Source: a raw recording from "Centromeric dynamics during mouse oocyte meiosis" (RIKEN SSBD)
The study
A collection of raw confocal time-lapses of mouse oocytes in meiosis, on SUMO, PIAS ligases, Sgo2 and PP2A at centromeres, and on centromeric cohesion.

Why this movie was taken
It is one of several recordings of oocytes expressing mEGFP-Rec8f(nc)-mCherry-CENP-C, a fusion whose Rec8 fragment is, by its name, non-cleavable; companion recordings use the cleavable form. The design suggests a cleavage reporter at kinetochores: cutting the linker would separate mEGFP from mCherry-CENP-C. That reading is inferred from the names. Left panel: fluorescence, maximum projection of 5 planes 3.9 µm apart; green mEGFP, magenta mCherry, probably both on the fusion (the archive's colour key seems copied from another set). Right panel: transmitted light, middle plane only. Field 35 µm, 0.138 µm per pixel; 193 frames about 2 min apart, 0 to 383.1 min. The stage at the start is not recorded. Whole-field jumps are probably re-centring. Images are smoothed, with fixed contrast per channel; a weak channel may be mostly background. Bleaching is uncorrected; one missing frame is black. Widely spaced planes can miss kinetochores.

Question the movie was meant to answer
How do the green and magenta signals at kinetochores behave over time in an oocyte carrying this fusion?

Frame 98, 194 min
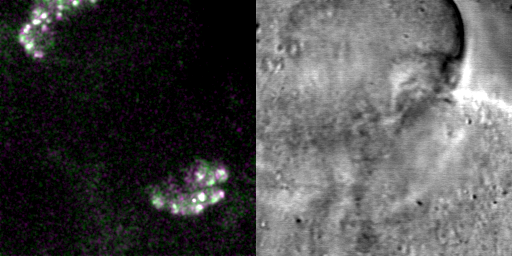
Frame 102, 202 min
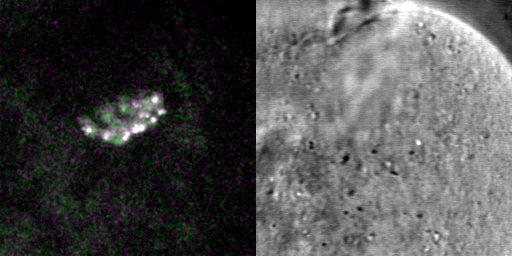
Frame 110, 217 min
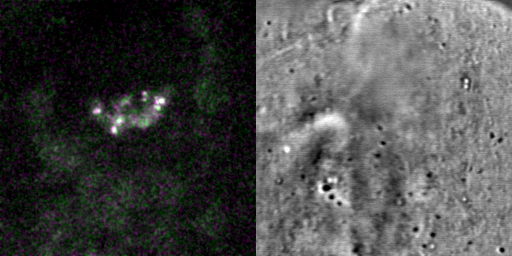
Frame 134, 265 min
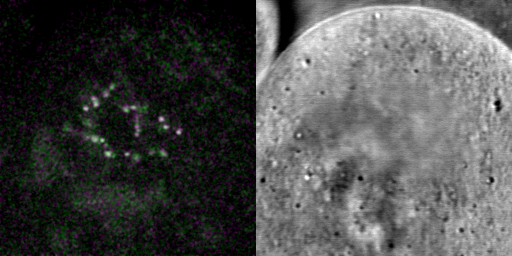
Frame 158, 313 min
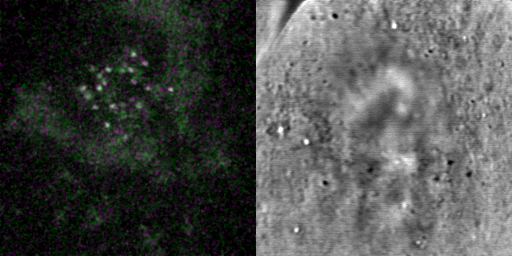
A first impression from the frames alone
Egg kinetochore foci become more numerous and individually dimmer 90-120 min after homologues part, suggesting delayed sister kinetochore splitting. Frames: a few large bright foci in a compact band (217-229 min) become many small dim ones (251-313 min), some in close doublets in the 251-265 min ring. Notes: resolved foci rise from about 15 to about 25 and each loses about half its brightness in both tags. Twenty dyads with fused sisters should give at most about 20 foci. Inference: sisters split as the chromosomes spread into prometaphase II, well after anaphase I, so resolvable separation may need spindle pulling as well as loss of core cohesion. It would also mean that the kinetochore-tethered uncleavable fragment does not glue sisters. Unstacking, bleaching and noise are real alternatives, and the other non-cleavable oocyte does not pass about 20 foci.

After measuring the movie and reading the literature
Egg kinetochore dots spread out in prometaphase II
After the first meiotic division, an egg's clumped kinetochore dots spread apart and more of them can be counted, as published for entry into prometaphase II, but this recording cannot show when sister kinetochores split.

The moment when sister kinetochores split cannot be measured here: planes are 3.9 um apart, projected, and the chromosomes are clumped when it would matter.

After anaphase I the chromosomes left in the egg gather into a tight cluster, then scatter as the second spindle forms. The first reader saw a few bright dots become many small dim ones and proposed that sisters split at that moment.

The rise in number is real. With detection in both tags, the median goes from 15 at 75-90 min after anaphase I to 22 at 120-150 min, when 60% of frames exceed the 20 expected of fused dyads. All three other non-cleavable oocytes show a dip and rise, but only one of them often exceeds 20 later. One cleavable oocyte of two shows it too; the second was not usable.

The halving of each dot is not confirmed. A wide aperture falls from about 3500 to 2200, but contrast above local haze does not drop in the main movie (48.5 to 55.6, p=0.19). It falls by a third in one oocyte of four, L2. Most summed signal is lost before the count rises. Overlap in projection, and some saturation in the compact stage, make the early dots unreliable as a brightness reference.

Is the rise unpacking or splitting? Count follows cluster footprint in all four non-cleavable oocytes. With time removed this holds clearly in three; in the fourth, L8, time predicts count even at matched footprint (15 rising to about 20), which favours late splitting there. In the main movie the footprint-matched test could not be made. So unpacking is the main cause in most, and late splitting is not excluded.

Late dots probably include single sisters in the main movie and L8: dimmed meiosis I frames give 19-23 detections, near the 22 seen. Against this, their contrast resembles modelled fused foci, and the model depends on optical depth. L2 and L6 stay at 14-17.

The literature already covers the event. Tracking of 40 centromeres in live mouse oocytes gave about 80 min from anaphase I to prometaphase II, then scattering and inter-centromere distance growing from 0.5 to 1.6 um (PMC6680117). Splitting has been placed in late anaphase or telophase I and linked to separase (PMC8629431; PMC12436617), and a review states it is not caused by bipolar attachment (PMC9656630). The likely source paper was not available.

Verdict: more resolvable foci, no general halving, timing of splitting undetermined, and a published transition into prometaphase II. Cause and mechanism are untested.

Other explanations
1. Sister splitting itself occurs at about 90-120 min, with spindle pull: about 12%. For: L8 gains foci at matched footprint with slightly lower contrast (about 60 to 50); L2 contrast falls by a third. Against: in L2 count does not rise at matched footprint; main and L6 do not dim; papers place individualisation in late anaphase/telophase I (PMC8629431; PMC12436617). A splitting hidden in the compact cluster is not resolvable.

2. Pure unstacking of 20 foci still fused: about 7%. For: L2 and L6 at 14-17; modelled fused contrast fits. Against: more than half of main frames at 120-200 min exceed 20.

3. Noise, threshold or bleaching: about 3%. Against: two-tag detection, repeats in four oocytes; bleaching cannot add foci.

4. Unloading of the fusion after telophase, or projection of a compact mass looking brighter, as the cause of dimming (compatible with the best explanation). Total signal drops before the spread in 4 of 4; the two cannot be separated here.

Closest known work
PMC6680117 (opened) is nearest. Same: live mouse oocytes, anaphase I to metaphase II, all 40 centromeres tracked in 6 oocytes, chromosomes most compact at interkinesis, prometaphase II about 80 min after anaphase I, scattering, inter-centromere distance 0.5 then 1.6 um. Differs: 3D tracking with a chromatin label, no tethered Rec8 fragment. Left as new: only that the same spread is seen with this reporter, which is minor.

PMC8629431 (opened). Centromeric cohesin is protected until late telophase I, then REC8 cleavage makes sister kinetochores split, before bi-orientation in meiosis II. Differs: mechanism and an earlier time.

PMC12436617 (opened passages). Individualisation in late anaphase I, dependent on separase, citing Gryaznova 2021 and Ogushi 2021.

PMC9656630 (opened passages). Review: individualisation is not due to the change to bipolar attachment.

PMC8013787 (opened passages). Background on meiosis II biorientation.

Gryaznova 2021 was not found in the open set.

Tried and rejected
- Low-threshold detection gave more than 100 peaks per frame and was replaced by a two-channel criterion.
- Aperture integrals were rejected for per-focus brightness because neighbour halos inflate them in the compact stage.
- Early doublets. The ~1 um neighbour excess before the spread (main g 2.61 at 75-100 min) was dropped as evidence. Modelled fused foci in a compact cluster already give 28-50% with a neighbour under 1.1 um. Main at 75-90 min exceeds this (71%), but L2 (50%), L8 (50%) and L6 (36%) do not.
- Forward model: 20 fused foci give 10-19 detections in the median depending on optical depth; not decisive.
- Attenuated meiosis I frames: approximate, noise restored from shifted residuals.
- Frame-to-frame changes of count and footprint correlate in 3 of 4 (0.37, 0.35, 0.47) but not in L8 (-0.08).
- Not run: tracking of individual foci, because 2-min steps, fast motion and missing planes make it unreliable.

